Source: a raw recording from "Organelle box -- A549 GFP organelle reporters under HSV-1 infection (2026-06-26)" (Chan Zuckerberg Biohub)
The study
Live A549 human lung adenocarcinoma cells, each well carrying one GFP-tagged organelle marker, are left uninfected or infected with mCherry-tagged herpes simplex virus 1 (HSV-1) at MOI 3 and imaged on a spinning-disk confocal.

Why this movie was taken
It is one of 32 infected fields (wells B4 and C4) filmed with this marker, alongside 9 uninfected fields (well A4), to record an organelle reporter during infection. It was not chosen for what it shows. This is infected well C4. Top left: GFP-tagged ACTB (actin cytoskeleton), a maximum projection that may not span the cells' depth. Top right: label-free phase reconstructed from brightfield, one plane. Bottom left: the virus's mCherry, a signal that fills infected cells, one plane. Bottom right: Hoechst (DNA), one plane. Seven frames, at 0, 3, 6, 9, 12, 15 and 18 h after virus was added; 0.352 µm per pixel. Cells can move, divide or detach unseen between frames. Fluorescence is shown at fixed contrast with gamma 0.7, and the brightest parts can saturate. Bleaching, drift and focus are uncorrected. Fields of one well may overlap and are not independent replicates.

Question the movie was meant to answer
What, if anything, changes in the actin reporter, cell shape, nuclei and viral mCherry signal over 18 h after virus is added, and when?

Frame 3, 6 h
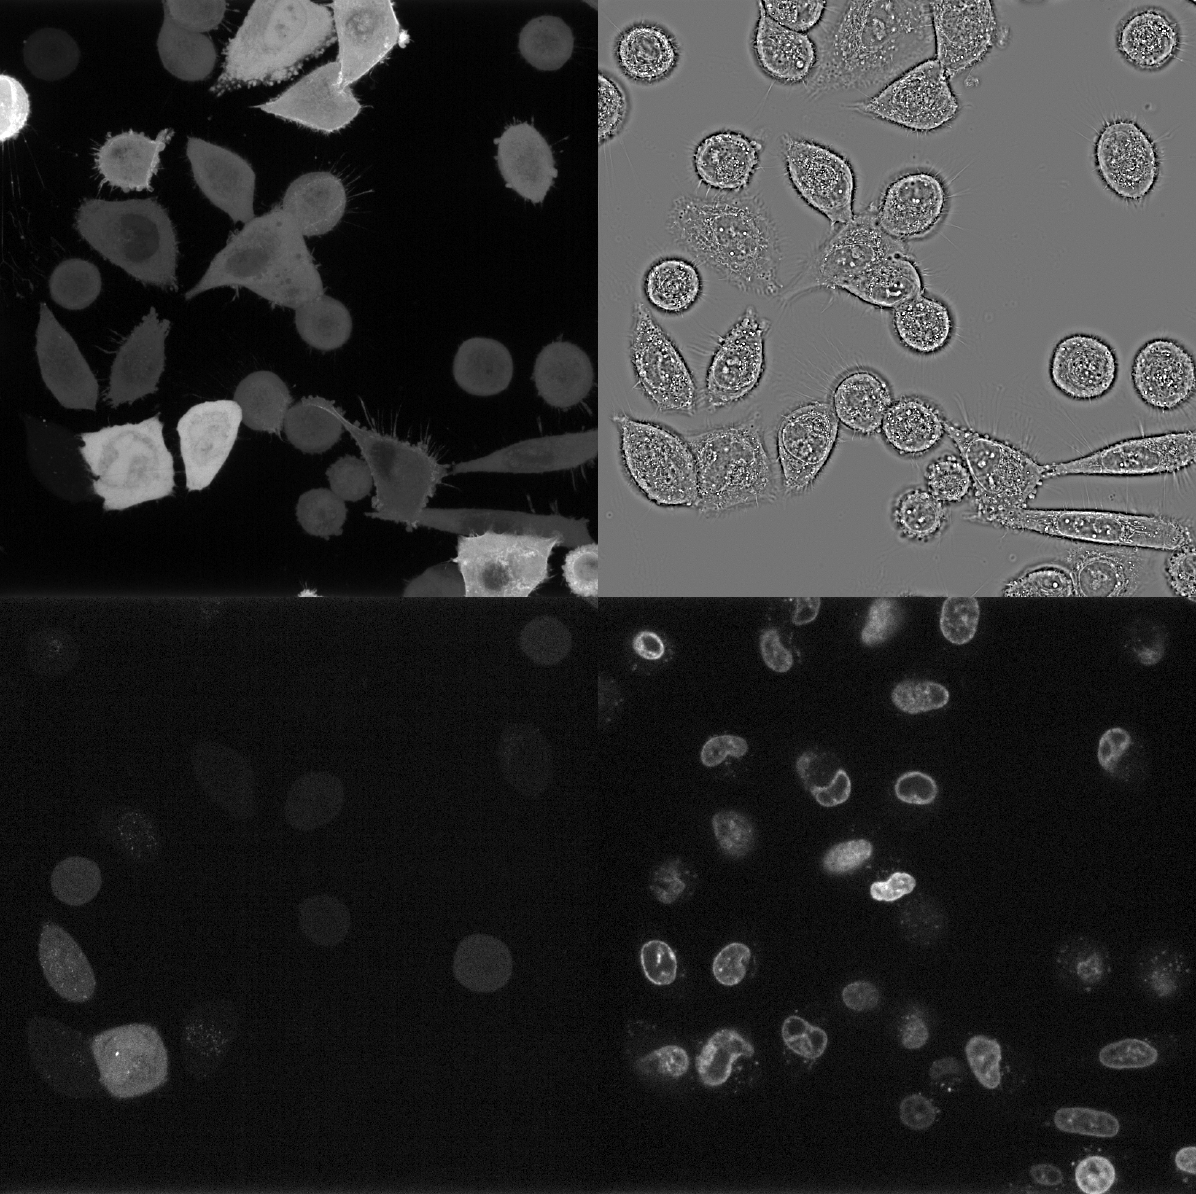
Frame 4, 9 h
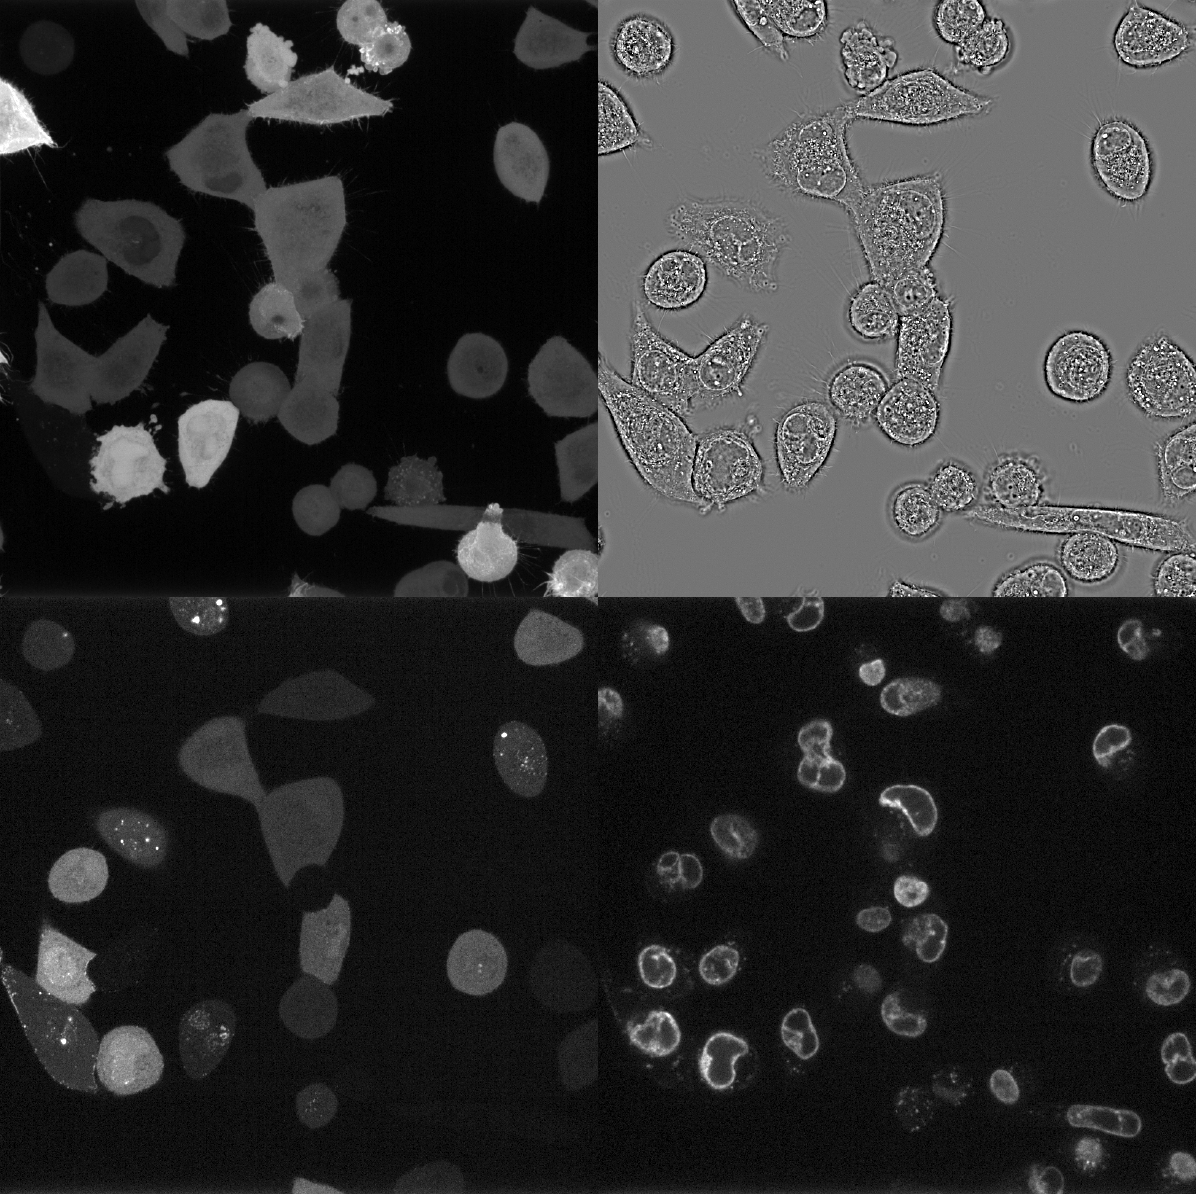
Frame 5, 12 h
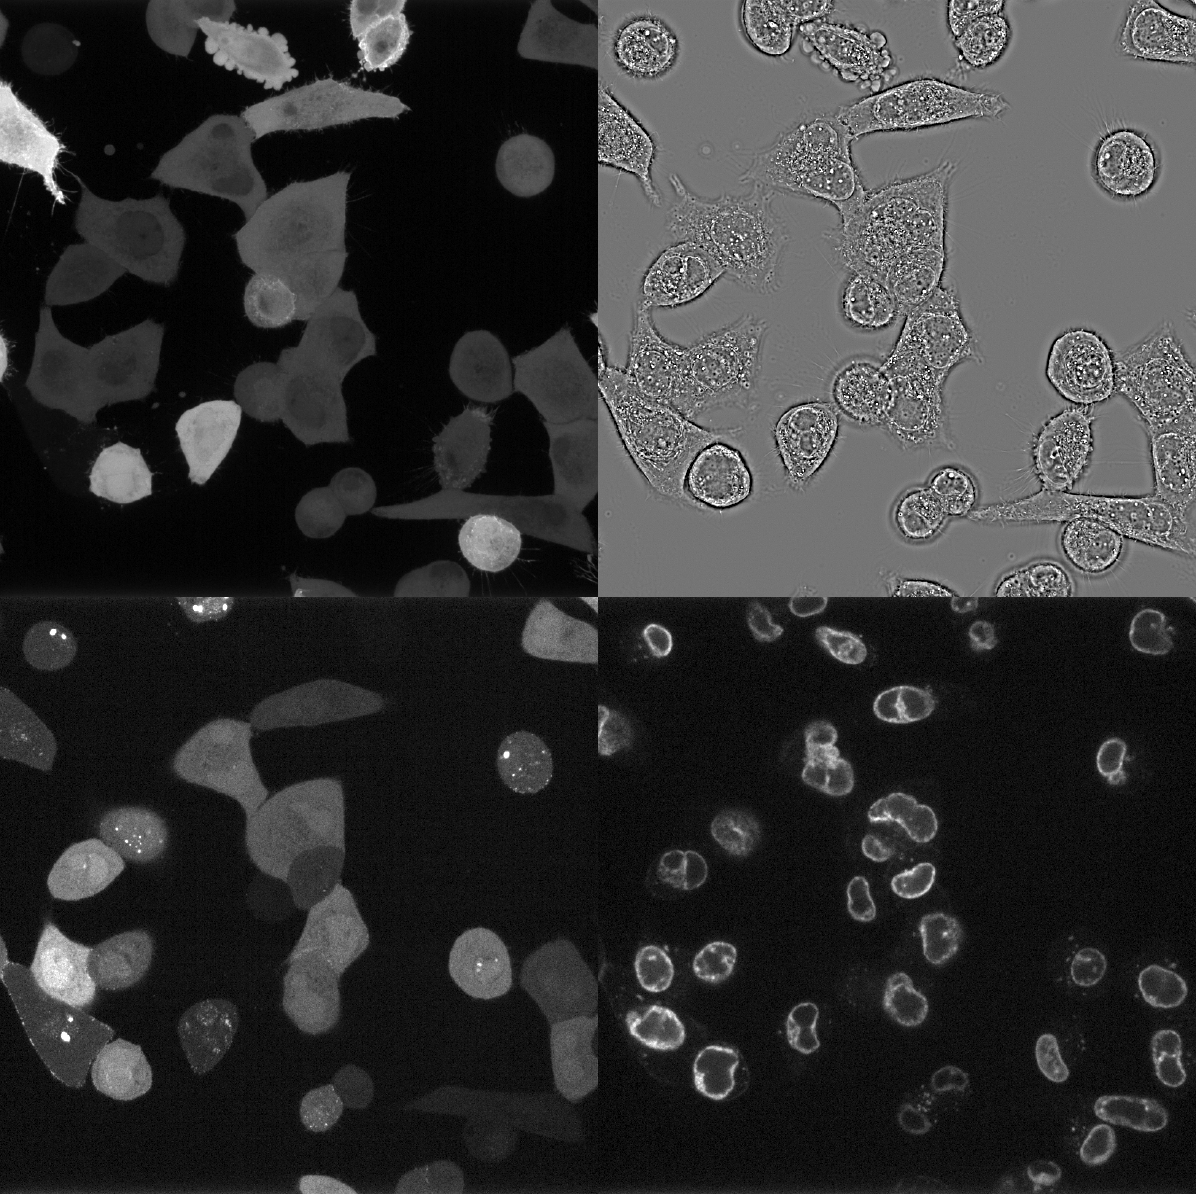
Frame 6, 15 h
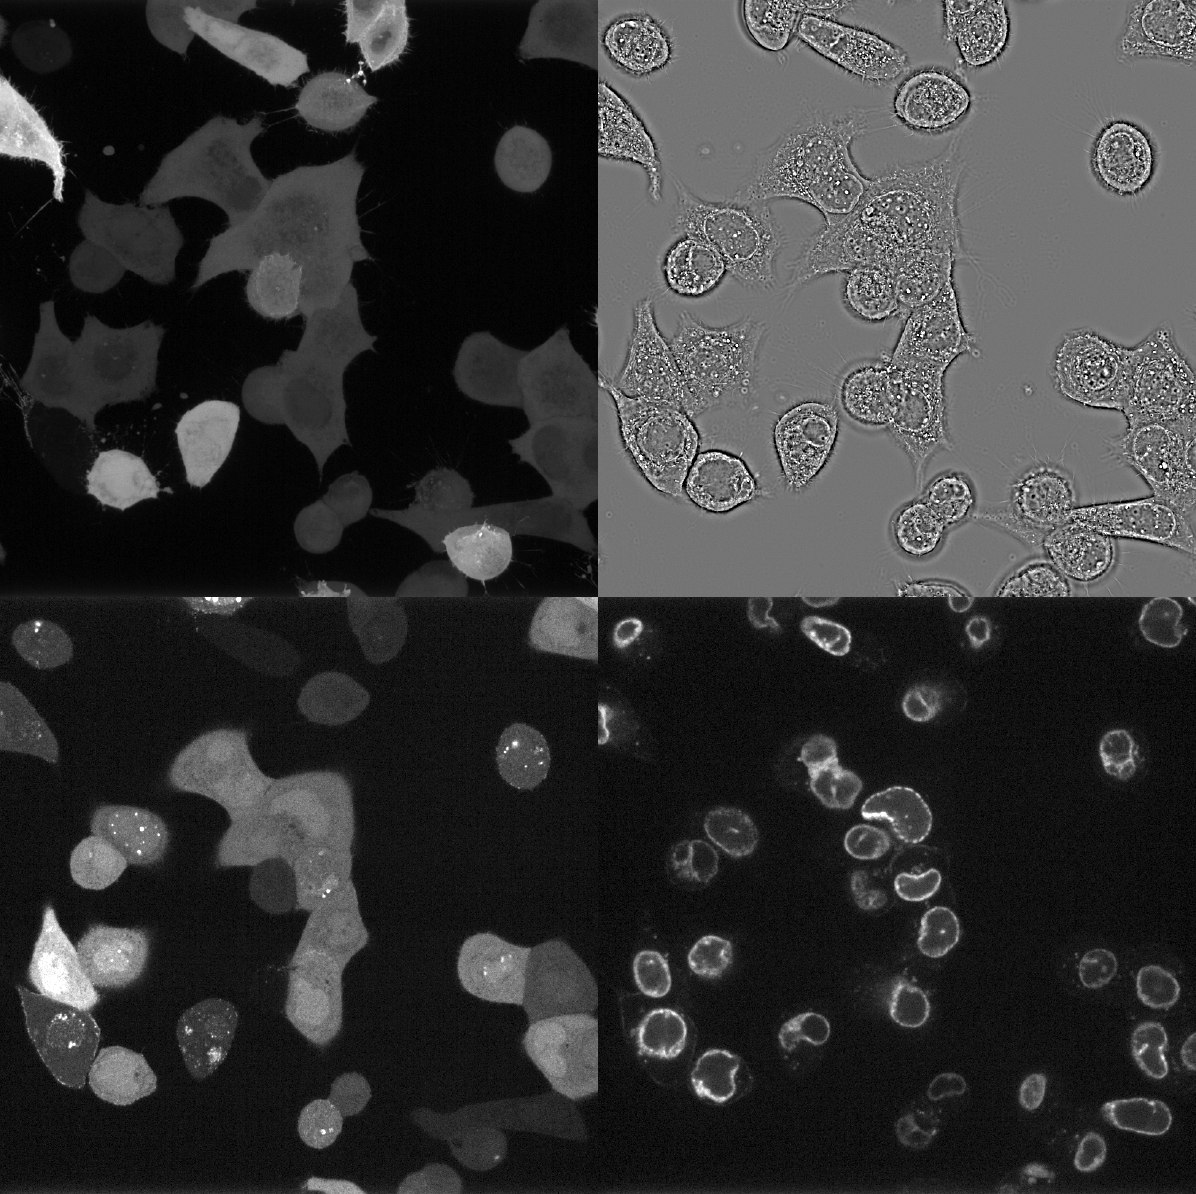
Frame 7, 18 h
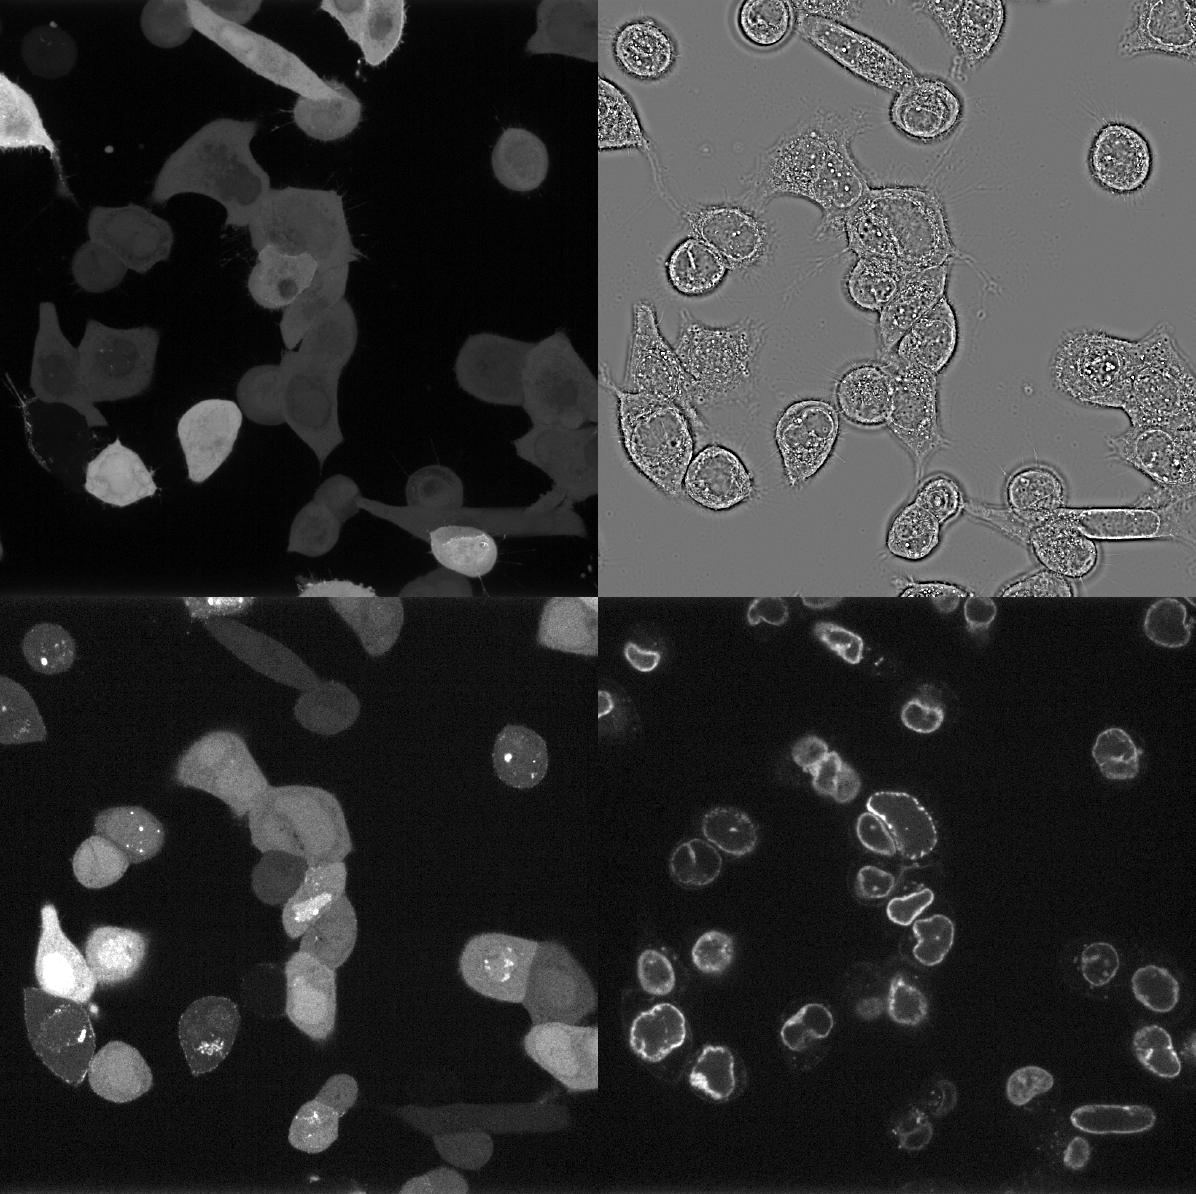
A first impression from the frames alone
Two persistent viral-signal patterns: speckled with weak diffuse mCherry, or evenly filled. Seen: from 6 to 9 h some cells show bright mCherry specks over weak diffuse signal and several keep this pattern to 18 h, while neighbours fill evenly and brighten. Inference: infections may follow different courses, for example stalled or low-output infection with aggregated viral protein versus productive expression. Specks could also be incoming virus, assembly sites, lysosomes or autofluorescence. High GFP-actin alone does not explain it, since the first bright mCherry cell is equally GFP-bright and fills diffusely.

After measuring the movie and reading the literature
Herpes-infected cells glow speckled or evenly
Of 76 cells infected with a red-tagged herpes virus and followed by computer, 17 kept bright red dots from 9 to 18 hours (15 of these held up when checked by eye), 40 never had strong dots and 19 changed; the dots may be virus shell protein, but this was not tested.

The specks are real and come with infection. They appear by 6 h, are mCherry-only (246 specks), occur in all four infected fields opened, and were absent from 357 uninfected nucleus-frames. That argues against autofluorescence, bleed-through and, with none at 0-3 h in the main field, incoming virus.

The strongest claim kept is persistence. Of 76 tracks, 17 were strongly speckled at 9, 12, 15 and 18 h, 40 never, and 19 changed. Checking all 17 by eye removed two mislinked tracks, leaving 15. Keeping the state from 9 to 18 h exceeds a within-field shuffle (17 against 7.1), and speck height fits two components better than one at all four times. So there are two common looks, but not two sealed classes: a quarter of tracks change.

The reader's 'weak diffuse' half fails as a rule. Cells speckled at 9 h were brighter then (97 vs 48) and equal at 18 h (253 vs 251). Growth was lower at mid-range matched signal (1.47 vs 2.56 fold, p=0.015, uncorrected), but not at lower matched signal. The DNA rim gave no stable link, though it was lower at 18 h in speckled cells (0.87 vs 1.01). Stalled infection is weakly supported, and virus output was not measured.

HSV-1 capsids assemble in the nucleus and leave through the cytoplasm (established knowledge). Many foci lie inside the Hoechst rim, and at least four cells show a beaded edge. Foci enlarge: in 13 of 17 persistent tracks from 9 to 18 h. Labelled capsids or capsid-protein foci are thus the leading reading, at about 0.6 and by inference. Two expected signs failed when tested across tracks: only 28 of 49 began mostly nuclear, the nuclear share did not fall (0.67 to 0.65), and foci did not become fewer.

Why many cells only fill is open. Weak specks can hide in bright cells (injected height 100 mostly missed above diffuse signal 100; 400-700 mostly found). A mixed or recombined stock, stage and expression level remain. mCherry is a single plane, so projection or averaging cannot create the specks, but movement in depth can change counts, and clipping blunts the brightest.

The nearest paper opened, PMC3432071, already reports nuclear foci and cell classes for tagged VP26 in HSV-1. What remains is single-cell persistence beside evenly filled neighbours, in four fields from two wells. The record does not name the tagged gene; genotype, VP5 and LAMP1 staining and full stacks would decide.

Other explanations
A. Why two looks?
1. One course with different stage or expression, plus masking of weak specks. About 0.45. For: 19 of 76 tracks change state; injected weak specks vanish in bright cells. Against: 15 eye-checked cells stay strongly speckled for 9 h; strong injected specks are mostly found; two components in height.
2. Mixed or recombined stock: mCherry on a structural protein in some genomes, soluble in others. About 0.3. For: persistence, two components, rimmed nuclei without strong specks; PRV mixtures made on purpose give both looks. Against: switching cells; no genotype data.
3. Stalled or low-output infection in speckled cells. About 0.1. For: at matched 9 h signal 80-200 they grew less (1.47 vs 2.56 fold, n=10 vs 20, p=0.015 uncorrected); rim lower at 18 h (0.87 vs 1.01, p=0.02). Against: no difference at matched 30-80 (n=6 vs 12, p=0.75); pooled 30-200 p=0.06; equal diffuse signal at 18 h; rim equal at 9 h once matched. Output not measured.

B. What are the specks?
4. Lysosomal or other cytoplasmic aggregates of mCherry. About 0.2, for perinuclear specks. For: 20 of 49 tracks start mostly perinuclear. Against: many foci lie inside the Hoechst rim. LAMP1 untested.
5. Non-capsid viral nuclear protein, e.g. in replication sites. About 0.1. For: foci inside the rim. Against: beaded cell edges in at least four cells.
6. Autofluorescence or bleed-through. About 0.02. Against: 0 of 357 uninfected nucleus-frames; no GFP or Hoechst counterpart.
7. Incoming virus. About 0.03. Against: none at 0-3 h in 62 main-field nucleus-frames; foci grow.
8. Focus, clipping, compression or tracking as the whole cause. About 0.03. Plane can change counts, and 2 of 17 persistent tracks were mislinked, but specks recur for hours and in four fields.

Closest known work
Nearest: PMC3432071 (opened by passages). HSV-1 with fluorescent VP26; cells scored as no nuclear VP26, single nuclear capsids, grainy, or aggregates; aggregates in 25% of nuclei at 6 h and 70% at 10 h for one GFP-VP26 virus; aggregation depends on tag, cell type and stage. Same: nuclear foci, timing, cell-to-cell classes. Differs: fixed Vero time points for that scoring; the passages read do not follow single cells or describe a class filled evenly. That is all that is left as new.

PMC3116869 (opened by passages): PRV VP26-mRFP gives nuclear then cytoplasmic puncta; a second virus with a soluble reporter fills cells. Same: both looks. Differs: PRV, neurons, two viruses mixed on purpose; the order was not confirmed here.

PMC4664988 (opened by passages): PRV VP26 fusions, mCherry included, show capsids and large 'assemblons' at 6 h. Differs: PRV, one fixed time.

PMC7948757 (opened by passages): HSV-1 ICP0/gC reporter, four localisation stages with strong cell-to-cell variation. Differs: other proteins, classes are stages.

PMC5671993, PMC12153267, PMC6570482 (not opened; openings only): single-cell variability in HSV-1 expression or outcome, no speck patterns in the openings.

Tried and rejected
- Speckled cells as a dim class: rejected as a general rule.
- Twofold diffuse gap between always-strong and never-strong cells lit at 6 h (160 vs 338 at 18 h): not used, because the strong class is defined relative to diffuse signal, which favours dim cells.
- Speck class predicting the DNA rim: higher at 9 h (0.91 vs 0.80, p=0.03), equal when matched for diffuse signal (0.83 vs 0.84, p=0.89), equal at 12 h (p=0.90), lower at 18 h (0.87 vs 1.01, p=0.02). No stable prediction.
- My own claim that specks start nuclear and then turn cytoplasmic, and become fewer: tested, not supported overall; withdrawn except as seen in single cells.
- GFP level as cause: no difference.
- Failed scripts: a check stopped at an unsupported argument and was rerun; a check was a syntax error. One crop in a check ('main round right') missed its target.
- Of the automatic tracks only the 17 always-strong were all checked by eye (two wrong).

